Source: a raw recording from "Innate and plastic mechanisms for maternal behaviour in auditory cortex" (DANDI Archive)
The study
Mouse pups away from the nest emit ultrasonic distress calls, and virgin females can learn to retrieve them while co-housed with a mother and litter. The authors imaged calcium in excitatory or inhibitory neurons of female auditory cortex during pure tones, recorded pup calls and calls morphed in tempo, to ask how much call sensitivity is innate and how pup experience and oxytocin shape it.

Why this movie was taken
It is one of many recordings across mice, cell types and sound sets, not chosen for what it shows. It films the left auditory cortex in vivo of a pup-experienced virgin female (C57BL/6) while prototypical calls, those with the most common interval between syllables, were played; the session name lists calls 71b, j6a and 61f. Sound times are not stored. The single grey panel is two-photon imaging of a calcium indicator (type not recorded) in excitatory neurons; a cell brightens as calcium rises with firing. Frames are 0.256 s apart (3.9 Hz). The clip lasts 59.14 s, from raw frames 610-843 of 1220. Each frame is a 3-frame running mean (0.8 s), lightly smoothed, so fast changes are blurred. Contrast is fixed. Motion and bleaching are uncorrected, so tissue shifts can also change brightness. The scale is not recorded, and the picture may be rotated or mirrored.

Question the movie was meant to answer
Do excitatory neurons in the auditory cortex of a pup-experienced virgin change their calcium signal while prototypical pup calls are played, and if so which cells and when?

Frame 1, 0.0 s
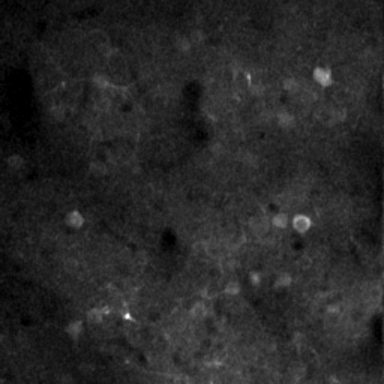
Excitatory neurons of the left auditory cortex lie here in a web of their own dendrites and axons, with blood vessels running between them as indicator-free dark gaps. Sound reaches these cells through the thalamus and other cortical neurons. When they spike, calcium enters through voltage-gated channels and binds the indicator, which brightens within fractions of a second and fades more slowly as calcium is pumped out. In other studies, auditory cortex responses to natural sounds can be sparse and vary between neighbouring neurons (PMC5830453), and single-unit call responses in the left auditory cortex grow while virgins are co-housed with a mother and pups, a plasticity that oxytocin promotes (PMC8387235). This movie asks which cells in this pup-experienced virgin signal during prototypical calls; without sound times, no event can be tied to a particular call.

The network looks mostly quiet, with many somata barely above the diffuse neuropil glow. A few cells stand out. One, the right member of a mid-field pair, shows a bright cytoplasmic rim around a dimmer but still lit centre, either because its nucleus holds less indicator or because calcium has just entered the cytoplasm. Several others look filled, perhaps because indicator has entered the nucleus or the optical plane grazes the cell. A small, very bright spot with thin processes is probably a neurite or a partly sectioned cell. A single frame cannot separate firing from high expression, so these brightnesses serve as the baseline.

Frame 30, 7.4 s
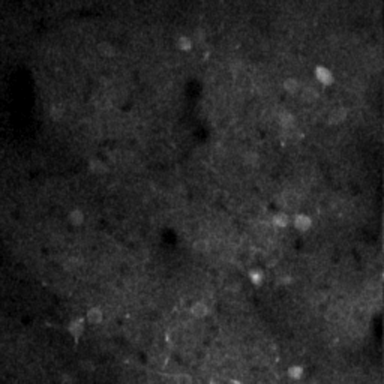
The clip opens in the middle of a small joint event, after which individual excitatory neurons fire in staggered bouts while most of their neighbours stay quiet. By 0.5–1.0 s the ring-shaped right member of the mid-field pair, a neuron on the far left, a small soma in the lower centre with its dendrites lit and processes at the lower edge all brighten within about half a second, then decay over a few seconds. Shared input would explain this timing. Between 3.6 and 5.1 s two widely separated neurons brighten, one near the upper edge and one near the lower edge, the latter with its processes lit. A third, a small neuron below the pair, follows by 6.1 s. All three are dimming by 7.4 s, probably as calcium is pumped out after short spike bursts. Their separate rises and steady neighbours argue against a shift of the whole tissue.

The right member fades by 4.9 s, then brightens again by 6.4 s. Its centre stays lit as the rim dims, and the rim leads again in the second rise, which suggests high cytoplasmic calcium at each onset and some indicator in the nucleus. The small bright spot loses over half its signal by 1.3 s and flashes again near 5.4 s, as expected of transients in a neurite. Whether calls drove any of this is unknown.

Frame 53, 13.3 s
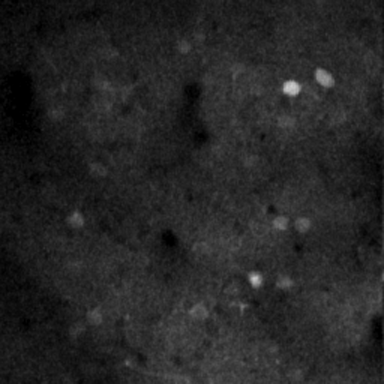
The network first shows a diffuse surge, then one excitatory neuron beside the steadily bright oval cell fires a strong burst, the largest transient so far. Around 7.7–8.4 s the neuropil glow rises across the whole field, with a mesh of neurites lit between the mid-field pair and the small neuron below it and a branched process above the lower-edge neuron, yet no soma surges to match. In visual cortex, such glow reflects many axons and dendrites and is coherent over long distances (PMC5519560), so cells outside the plane were probably active.

The burst neuron, barely above the neuropil at 9.5 s, appears at 10.2 s as a bright ring with one process lit, and by 10.5–10.8 s several dendrites radiate from it. By 11.3 s its centre has filled in, and by 13.3 s it is fading. Calcium probably entered the cytoplasm first, through channels in the plasma membrane, then spread into the nucleus, which holds some indicator. The dendrites fade before the soma, as expected where a large membrane area clears a small volume.

The small neuron below the pair dims until about 10 s, then peaks again near 12 s, suggesting a second bout. The far-left neuron, on the opposite side of the field, fires again near 12.5 s. The lower-edge neuron shows a weak second rise near 11.3 s, while the upper-edge neuron keeps fading. A shared call with different delays or spontaneous firing could explain this timing.

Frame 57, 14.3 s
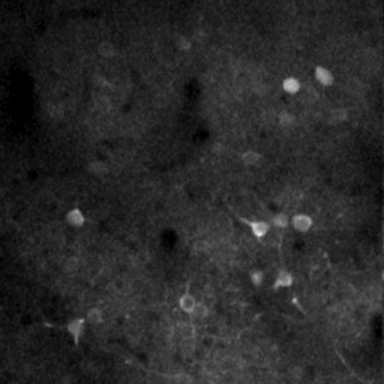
Several excitatory neurons now brighten almost together, the largest cluster so far in this clip, as the neuropil glow climbs across the whole field. From 13.8 s, a barely visible cell just left of the mid-field pair lights up with a thick, probably apical, dendrite. The pair's right member and the far-left neuron on the opposite side rise with it. By 14.1 s a triangular neuron at the lower left shows two processes, and by 14.3 s a ring-shaped soma with a process stands out in the lower centre. Bright rims again suggest recent calcium entry into the cytoplasm.

Fine neurites also appear between these cells, which probably share synaptic drive from a call or a spontaneous network event. The pair's left member, the burst cell and its oval neighbour do not join, so recruitment is selective. A slight tissue shift occurs at the same time, so a change in focal depth may add to some of these brightenings.

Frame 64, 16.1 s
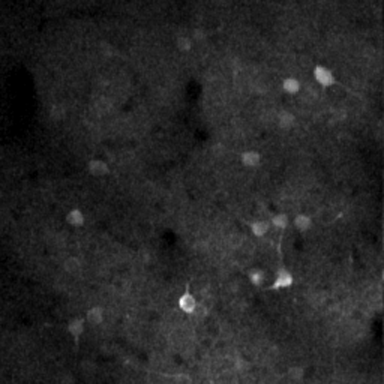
The clustered activity breaks into a sequence: the first neurons recover while others keep firing or join late. The cell with the thick dendrite and the triangular lower-left neuron peak near 14.6 s, then fade along with the right member of the mid-field pair, as expected when spiking stops and calcium is cleared. A neuron above this group rises by 14.6–14.8 s with a process lit, then declines.

The lower-centre ring neuron instead brightens until about 15.6 s and stays high. Its centre partly fills in, again consistent with calcium reaching the nucleus after the cytoplasm. The pyramidal cell below the mid-field pair also strengthens, with a long dendrite lit toward the pair, probably by back-propagating spikes. That dendrite passes the pair's left member, which stays nearly flat, so closeness does not predict recruitment.

Fine neurites in the lower field fade by 16.1 s, while the upper-right oval neuron brightens with a process. Different spike durations or successive inputs could produce this spread; a call remains only one possible trigger.

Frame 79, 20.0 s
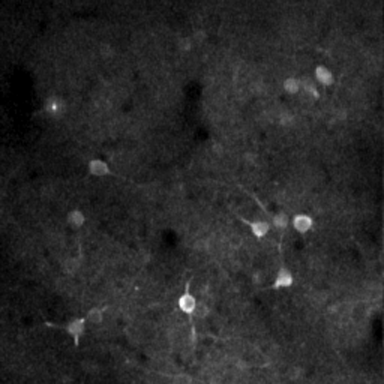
The network falls quiet, then many of the same excitatory neurons fire together again. From 16.1 to 18.7 s calcium is cleared: the lower-centre ring neuron loses most of its signal by 17.4 s and the pyramidal cell's dendrite goes dim. The opposite-side cell rises weakly from about 19 s, and the mid-field pair's right member leads the strong event, bright-rimmed by 19.5 s. By 20.0 s the ring neuron, the cell with the thick dendrite and the triangular lower-left neuron have surged with their processes lit, the pyramidal cell has brightened too, and the neuropil glow has climbed across the field.

This is about 5.5 s after the first large cluster, and the pair's left member again stays flat, which suggests shared, selective drive rather than chance. A repeated sound or a recurring spontaneous event would both fit. Membership varies: the neuron above the group does not rejoin and the burst cell remains in recovery, while a neuron in the left field, nearly dark in the first cluster, now fires with a process lit, and a point-like neurite or cell beside the large left vessel joins. A diagonal dendrite lights with the right member and may belong to it. Steady neighbours make a tissue shift an unlikely cause.

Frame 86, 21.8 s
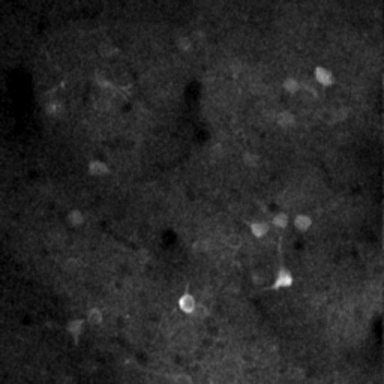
The second joint event is ending in the same staggered order as the first: most neurons stop spiking and clear calcium while two stay active longer. The pair's right member is already falling by 20.2 s and has lost its bright rim by 21.0 s, leaving an even glow, as expected if the cytoplasm clears faster than the nucleus. The triangular cell and the cell with the thick dendrite peak near 20.2–20.5 s, then fade, and the opposite-side cell dims too.

The ring neuron's dendrites dim before its soma, which still keeps a bright rim at 21.8 s. The pyramidal cell stays near its peak, probably through continued spiking. Because both cells also outlasted the others after the first cluster, response duration may be cell-specific.

The diagonal dendrite fades alongside the right member while the pyramidal soma stays bright, modestly favouring the earlier assignment. From 21.5 s, fine branched neurites light up near the large left vessel without an obvious soma, suggesting activity in cells outside the plane, though a small focal shift could contribute.

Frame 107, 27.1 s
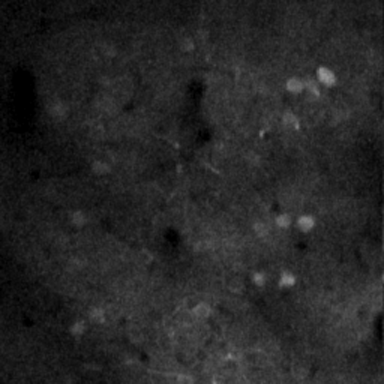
The shared event gives way to separate firing, followed by a weaker, partial reunion of some of the same neurons. The ring neuron loses most of its calcium by 23.6 s, and the pyramidal cell fades along with its dendrite, so their longer responses have ended too. The triangular lower-left neuron fires again at 23.6 s with a long process lit, and the point-like structure beside the large left vessel brightens with it. The small neuron below the pair, beside the pyramidal cell, brightens in steps from 22.5 s.

Between 25.3 and 26.1 s the mid-field pair's right member surges with a bright rim, then dims by 27.1 s. The cell with the thick dendrite, the pyramidal cell and its small neighbour rise slightly at the same moment, but the ring and triangular neurons do not follow. About 6 s after the last joint event, the same input may have arrived more weakly, or a smaller group may share it.

A curved neurite at the lower left lights twice (22.5 and 26.1 s), and a process by the upper-right oval cell near 25.3 s. By 27.1 s a tissue shift, probably partly in depth, may explain some newly visible neurites.

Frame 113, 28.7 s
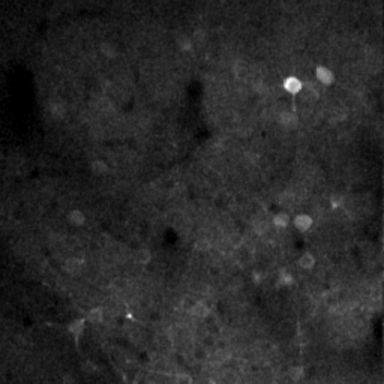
Several excitatory neurons fire again in a staggered run, led by a structure whose soma is not in view. The compact lower-left spot that was bright at the start of the clip flashes again: it lights from 27.4 s, peaks near 27.9–28.2 s with fine branches radiating from it, then fades. It is probably a dendrite of a deeper cell crossing the plane at a branch point, though a thinly sectioned soma is possible.

The round neuron beside the upper-right oval cell, which burst near 10–11 s, follows. Its rim brightens by 28.2 s, its centre fills and a thin process lights by 28.7 s, while the oval cell stays steady, so a burst of spikes is likelier than tissue movement. The triangular neuron rejoins weakly from 28.2 s with its processes lit.

A small ring-shaped cell below the mid-field pair and a compact structure to the pair's right join at 28.7 s, as the neuropil glow begins a steep rise in every part of the field. The pair's right member only starts to brighten and the pyramidal cell dims, so this is another partial ensemble. Some neurites seen at 27.1 s vanish as tissue resettles, supporting a brief focal shift.

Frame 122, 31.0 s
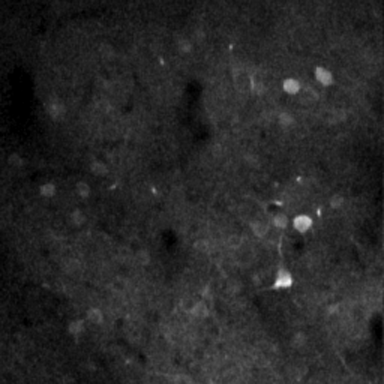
A field-wide surge recruits many scattered neurons for a second or two, then the mid-field pair's right member and the pyramidal cell below it fire together again. The neuropil glow peaks near 29 s, its highest level so far. With it the compact structure to the pair's right, the small ring-shaped cell below the pair and a faint soma on the left edge peak at 29.2–29.4 s, and two more left-side somata follow at about 30.0 and 30.5 s. Each fades on its own schedule while the tissue barely moves, so short bouts of firing are likelier than a focal shift. Nearby unchanged cells show that only a minority is recruited.

The right member's rim brightens by 30.2 s. The pyramidal cell climbs more gradually from 29.7 s and is brightest at 31.0 s, with its upper dendrite and a basal process lit, probably by a longer spike train. The right member has now risen about every 3–6 s through the clip, which could reflect a repeated sound or a slow, irregular spontaneous drive.

The round neuron beside the upper-right oval cell loses its process by about 29.7 s and keeps fading, while the triangular cell also clears calcium. The left member and lower-centre ring neuron show no clear surge. From 30.2 s, compact bright spots appear near the pair and far from it, probably active dendrites crossing the plane.

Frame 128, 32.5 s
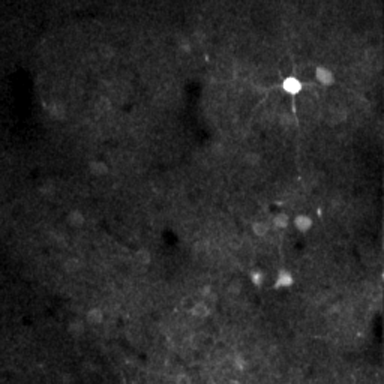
The round neuron beside the upper-right oval cell fires the longest-saturating burst so far, just as the previous pair of active cells recovers. Its soma starts to brighten at 31.7 s and saturates the display by 32.3 s, so its true peak is hidden. Its proximal process lights first, then several radiating dendrites and a long, thin process toward the mid-field pair, much as in its burst near 10–11 s. Back-propagating spikes cross such distances in milliseconds, so this order probably reflects calcium building up over many spikes until thin branches become visible. The spot near the long process's far end was already bright and dims meanwhile, so it probably belongs to another cell. The oval neighbour stays steady, arguing against a focal shift.

The pair's right member and the pyramidal cell clear calcium from about 31.5 s, the pyramidal cell more slowly. The cell with the thick dendrite brightens slightly near 31.5 s, and the small neuron beside the pyramidal cell brightens sharply by 32.5 s. The round neuron's earlier bursts, near 10 and 28.5 s, did not coincide with the right member's strongest rises, so the two probably do not follow one common drive.

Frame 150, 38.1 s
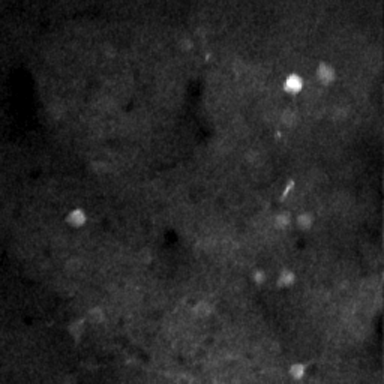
Firing passes from the pyramidal cell and its small neighbour to a scattered group led by the far-left neuron, while the round neuron slowly recovers from its very strong burst. The round neuron's long process and finer dendrites fade by 33.5–34.3 s, but its soma stays saturated through 37.1 s and only shows a dimmer edge at 38.1 s. Thin dendrites probably clear calcium faster, though continued spiking could also prolong the somatic signal.

The pyramidal cell brightens again at 33.5–34.3 s with its upper dendrite lit, then declines. Its small neighbour peaks at 33.0 s, falls by about 34.2 s and peaks again near 35.3 s. The tissue is still and the cells around it are steady, so these are probably two separate bursts.

By 37.1 s the far-left neuron has fired, with several processes lit that vanish by 38.1 s. The pair's right member brightens at the same time, and from 37.4–37.6 s the triangular neuron, a rod-like neurite above the pair and the lower-edge neuron light up too. The rod and lower-edge neuron begin before the tissue starts to move near 38 s, so activity, rather than depth alone, probably reveals them. The oval cell then dims and blurs as the shift begins.

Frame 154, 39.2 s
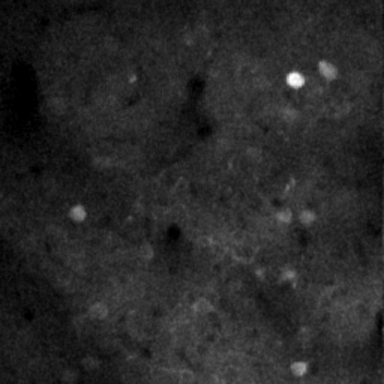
Activity winds down and no new cluster of neurons is recruited, so this is mainly a recovery phase. The rod-like neurite above the mid-field pair dims steadily and is faint by 39.2 s, and the small spot further up disappears by about 38.9 s. Calcium clearance after a dendritic transient would explain this, but the tissue is still drifting. The oval cell regains a sharp outline and fine neurites emerge in the lower centre, so these dendrites may also be leaving the focal plane.

The lower-edge neuron keeps a bright soma while a thin process, visible at 38.4–38.7 s, is lost by 39.2 s. That favours recent firing over a purely focal appearance, with the thin branch clearing first. The far-left soma fades slowly, and both members of the pair stay dim.

The round neuron is still near saturation with a full outline, so its dimmer edge at 38.1 s was probably a focal effect rather than recovery. About 7 s after its burst, continued spiking or slow somatic and nuclear clearance could sustain this.

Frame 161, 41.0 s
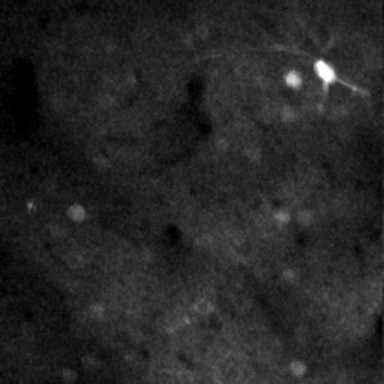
The oval neuron, steady for most of the clip, now fires a strong burst of its own while its round neighbour finally recovers. It rises slightly at 39.9 s as the process below it becomes clearer, climbs steeply by 40.5 s and saturates the display by 41.0 s. Several dendrites light up, along with a long, thin process curving toward the central vessel. As in the round neuron's burst, this spread over about a second probably reflects calcium building up over many spikes. The oval cell's high resting signal therefore did not mean it was unresponsive, and it can no longer serve as a fixed reference for focal shifts.

The round neuron falls below saturation and keeps dimming, about 9 s after its burst began. These close neighbours thus burst separately, as with the mid-field pair. The lower-edge neuron also fades, while a small spot beyond the far-left soma and a short neurite near the ring neuron appear, perhaps partly through drift. A call or spontaneous drive could have triggered the burst.

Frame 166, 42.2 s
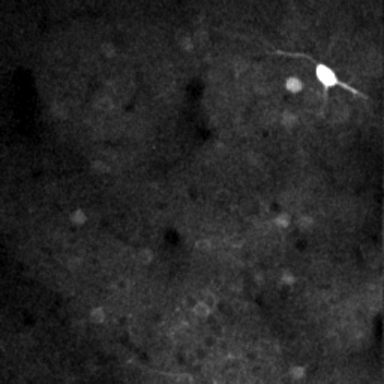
The oval neuron holds its calcium high, so its burst has probably continued or its clearance has barely begun. Its soma stays saturated and by 41.2 s fills its whole outline, which hides any further rise. The process toward the right stays lit, but the one below thins. The long curved stretch toward the central vessel fades by 41.5 s as a straighter branch emerges above it. Because the tissue is also moving, this probably reflects a fork seen at a new depth more than selective calcium clearance.

The round neuron's decline pauses at an intermediate level, while the far-left soma dims further and the spot beyond it is gone by about 42.0 s. In the lower field, the ring neuron sharpens, a lower-edge neurite appears and small round dark profiles emerge, probably unlabelled somata or indicator-poor nuclei. This joint change favours a focal shift over new firing, as the tissue returns toward its earlier position. No other neuron clearly joins the oval cell, so its burst remains isolated in this plane.

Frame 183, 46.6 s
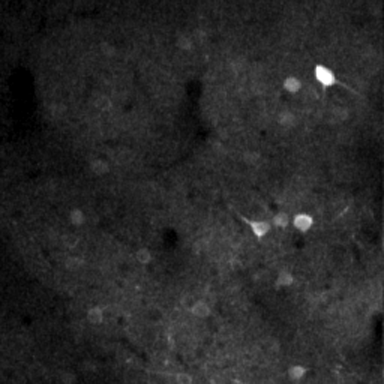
The mid-field pair's right member and the cell with the thick dendrite are firing together again, while the oval neuron's dendrites recover. The right member leads: it surges with a bright rim by 43.8 s, fills in by 44.5 s and dims through 45.8 s. The thick-dendrite cell emerges by 45.1 s, and by 46.6 s both cells are brighter, the right member's rim renewed and its partner's dendrite strongly lit, as expected from a second spike burst. The dim left member lies between them and does not join, so the input is again selective. The ring cell stays flat and the pyramidal cell only begins to rise at 46.6 s, so recruitment is weaker than in the earlier joint events. The right member's two rises are only about 3 s apart, against any fixed rhythm.

The oval neuron's long upper process is lost by about 45 s and its right process thins, but its soma stays saturated, the same order as in the round cell. The round cell itself rises slightly near 43.5 s before resuming its decline, perhaps from a few more spikes. The lower-edge neuron briefly brightens with a process at 45.1 s, probably a separate short burst.

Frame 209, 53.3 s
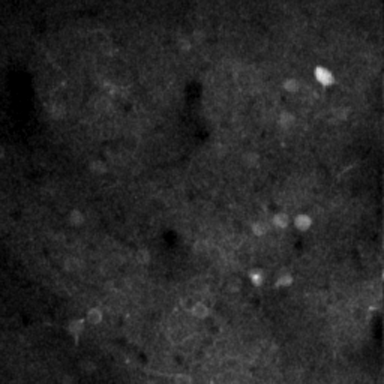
The joint bout peaks and ends, a second group including the lower-left neurons fires about 2 s later, and activity then reaches the pyramidal cell and its small neighbour. Near 47.1 s the thick-dendrite cell and the right member peak together with a weak rise in the pyramidal cell, so part of the earlier ensemble has returned. The thick-dendrite cell stays bright at 47.6 s but loses most of its signal by 48.9 s.

By 48.9 s the triangular lower-left neuron has fired with its processes lit, and the right member surges again, peaking at 49.4 s. The compact lower-left spot seen in earlier flashes and a second spot near the ring neuron light with them and peak at 49.4–49.7 s with short branches, probably dendrites of other active cells crossing the plane. The point-like structure beside the large left vessel, active in the 20 s event, peaks at 49.7 s. Onsets within about half a second across the field suggest shared drive, although a common trigger is unproven.

The pyramidal cell brightens modestly near 52.7 s and its small neighbour sharply by 53.3 s. The oval soma leaves saturation near 50 s, about 10 s after its burst began, showing the same prolonged somatic recovery as its round neighbour.

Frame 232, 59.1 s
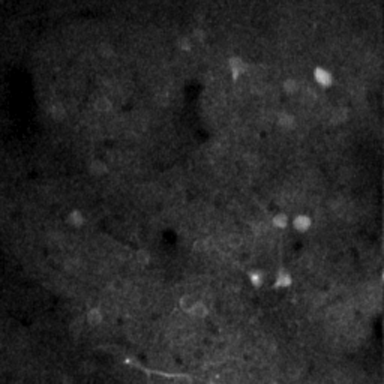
The right member of the mid-field pair fires twice more, and the second bout brings back much of the early ensemble. At 54.3 s it brightens with the far-left neuron, its partner near 37 s; both then clear calcium. By 57.1 s its bright rim returns as the pyramidal cell rises. Within the next half second the lower-centre ring neuron itself fires, bright-rimmed with its upper process lit, for the first clear time since the event at 20 s. The cell with the thick dendrite brightens weakly alongside, and the neuropil glow rises across the field. The pyramidal cell peaks near 58 s with its upper dendrite and basal process lit, probably from a longer spike train, while the left member beside that dendrite stays nearly flat. The triangular neuron does not join, so the reunion is incomplete.

At 58.1–58.4 s a different neuron near the upper edge, silent until now, lights up with its process, then fades. The pyramidal cell's small neighbour surges again only at 59.1 s, as does a long lower-edge neurite; the tissue is nearly still, so drift is an unlikely cause. The oval cell is still recovering.

Overall, activity is sparse, with a repeatedly active right member and a core group that reassembles in part; without sound times, its call-driven share remains unknown.

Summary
Excitatory neurons of the auditory cortex integrate thalamic and cortical input. When they spike, calcium enters and the indicator brightens, then fades as calcium is cleared. Here firing is sparse, and most somata stay near the neuropil glow. A small joint event opens the clip (0.5–1 s), staggered solo bouts follow, and two large joint events come at 13.8–16 s and 19–21.8 s. Both recruit the mid-field pair's right member, the thick-dendrite cell, the triangular cell, the ring neuron, the pyramidal cell and the far-left cell, while the pair's left member stays nearly flat.

Later events recruit fewer of these cells: weakly near 26 s, right member with pyramidal cell near 30–31 s, right member with thick-dendrite cell at 43.8–47.6 s, and right member, pyramidal and ring cells, with the thick-dendrite cell weakly, near 57–58 s. Other scattered groups fire near 29, 37 and 49 s. The neuropil glow rises across the whole field several times, most strongly near 8, 14.6, 20 and 29 s. Two upper-right neighbours saturate the display separately, the round cell from 10 and again from 31.7 s, the oval cell from 39.9 s. After the two longest bursts dendrites recover within seconds, while the somata stay saturated for roughly 7–10 s and decline for many seconds more. Tissue drift, clearest near 27 and 38–42 s, makes some faint appearances uncertain.

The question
The movie answers this partly. Excitatory neurons do change their calcium signal during the session, and the cells and times are identifiable: the ring and pyramidal cells are bright at 16.1 s, the right member and pyramidal cell at 31.0 s, the oval cell with its dendrites at 41.0 s, and the pyramidal cell's small neighbour at 59.1 s. Compared with 0.0 s, these changes are selective, because neighbours often stay flat.

Whether pup calls caused them is not answered. Sound times are missing, and there is no silent comparison. Many of the same neurons also fire in recordings of this field made with tempo-morphed or mixed calls, so their activity here is not special to prototypical calls. The right member rises at irregular intervals of about 2–7 s or more, and the field-wide surges are irregular too, so neither reveals a fixed stimulus rhythm. One animal also cannot show an effect of pup experience.

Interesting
1. Strong bursts leave the soma bright for about 10 s after its dendrites begin to fade. This could reflect prolonged firing, or slow somatic and nuclear clearance. I am confident of the pattern, and the oval cell shows a similarly slow decline in another recording, but the cause is unsure and saturation hides the peaks. Cell-attached recording during imaging would separate these.

2. The ring, pyramidal, thick-dendrite and triangular cells tend to rise together and reassemble in part over 43 s, while the left member, even beside the pyramidal cell's active dendrite, stays flat. The ring and pyramidal cells also tend to rise together in two other recordings of this field. This suggests a recurring core group with variable extra members. Confidence is moderate, since the events are few. Motion-corrected traces from longer recordings, in silence and with timed calls, would show whether the group depends on sound.

3. Several somata brighten at the rim, then in the centre (for example 10.2–11.3 s), suggesting calcium reaches the nucleus. In hippocampal neurons calcium crosses the nuclear border freely and can trigger gene expression (PMC1950097). Confidence is low to moderate, because optical sectioning and indicator leaking into the nucleus also matter. Faster imaging with separate nuclear and cytoplasmic indicators, plus a structural marker for focus, would test it.

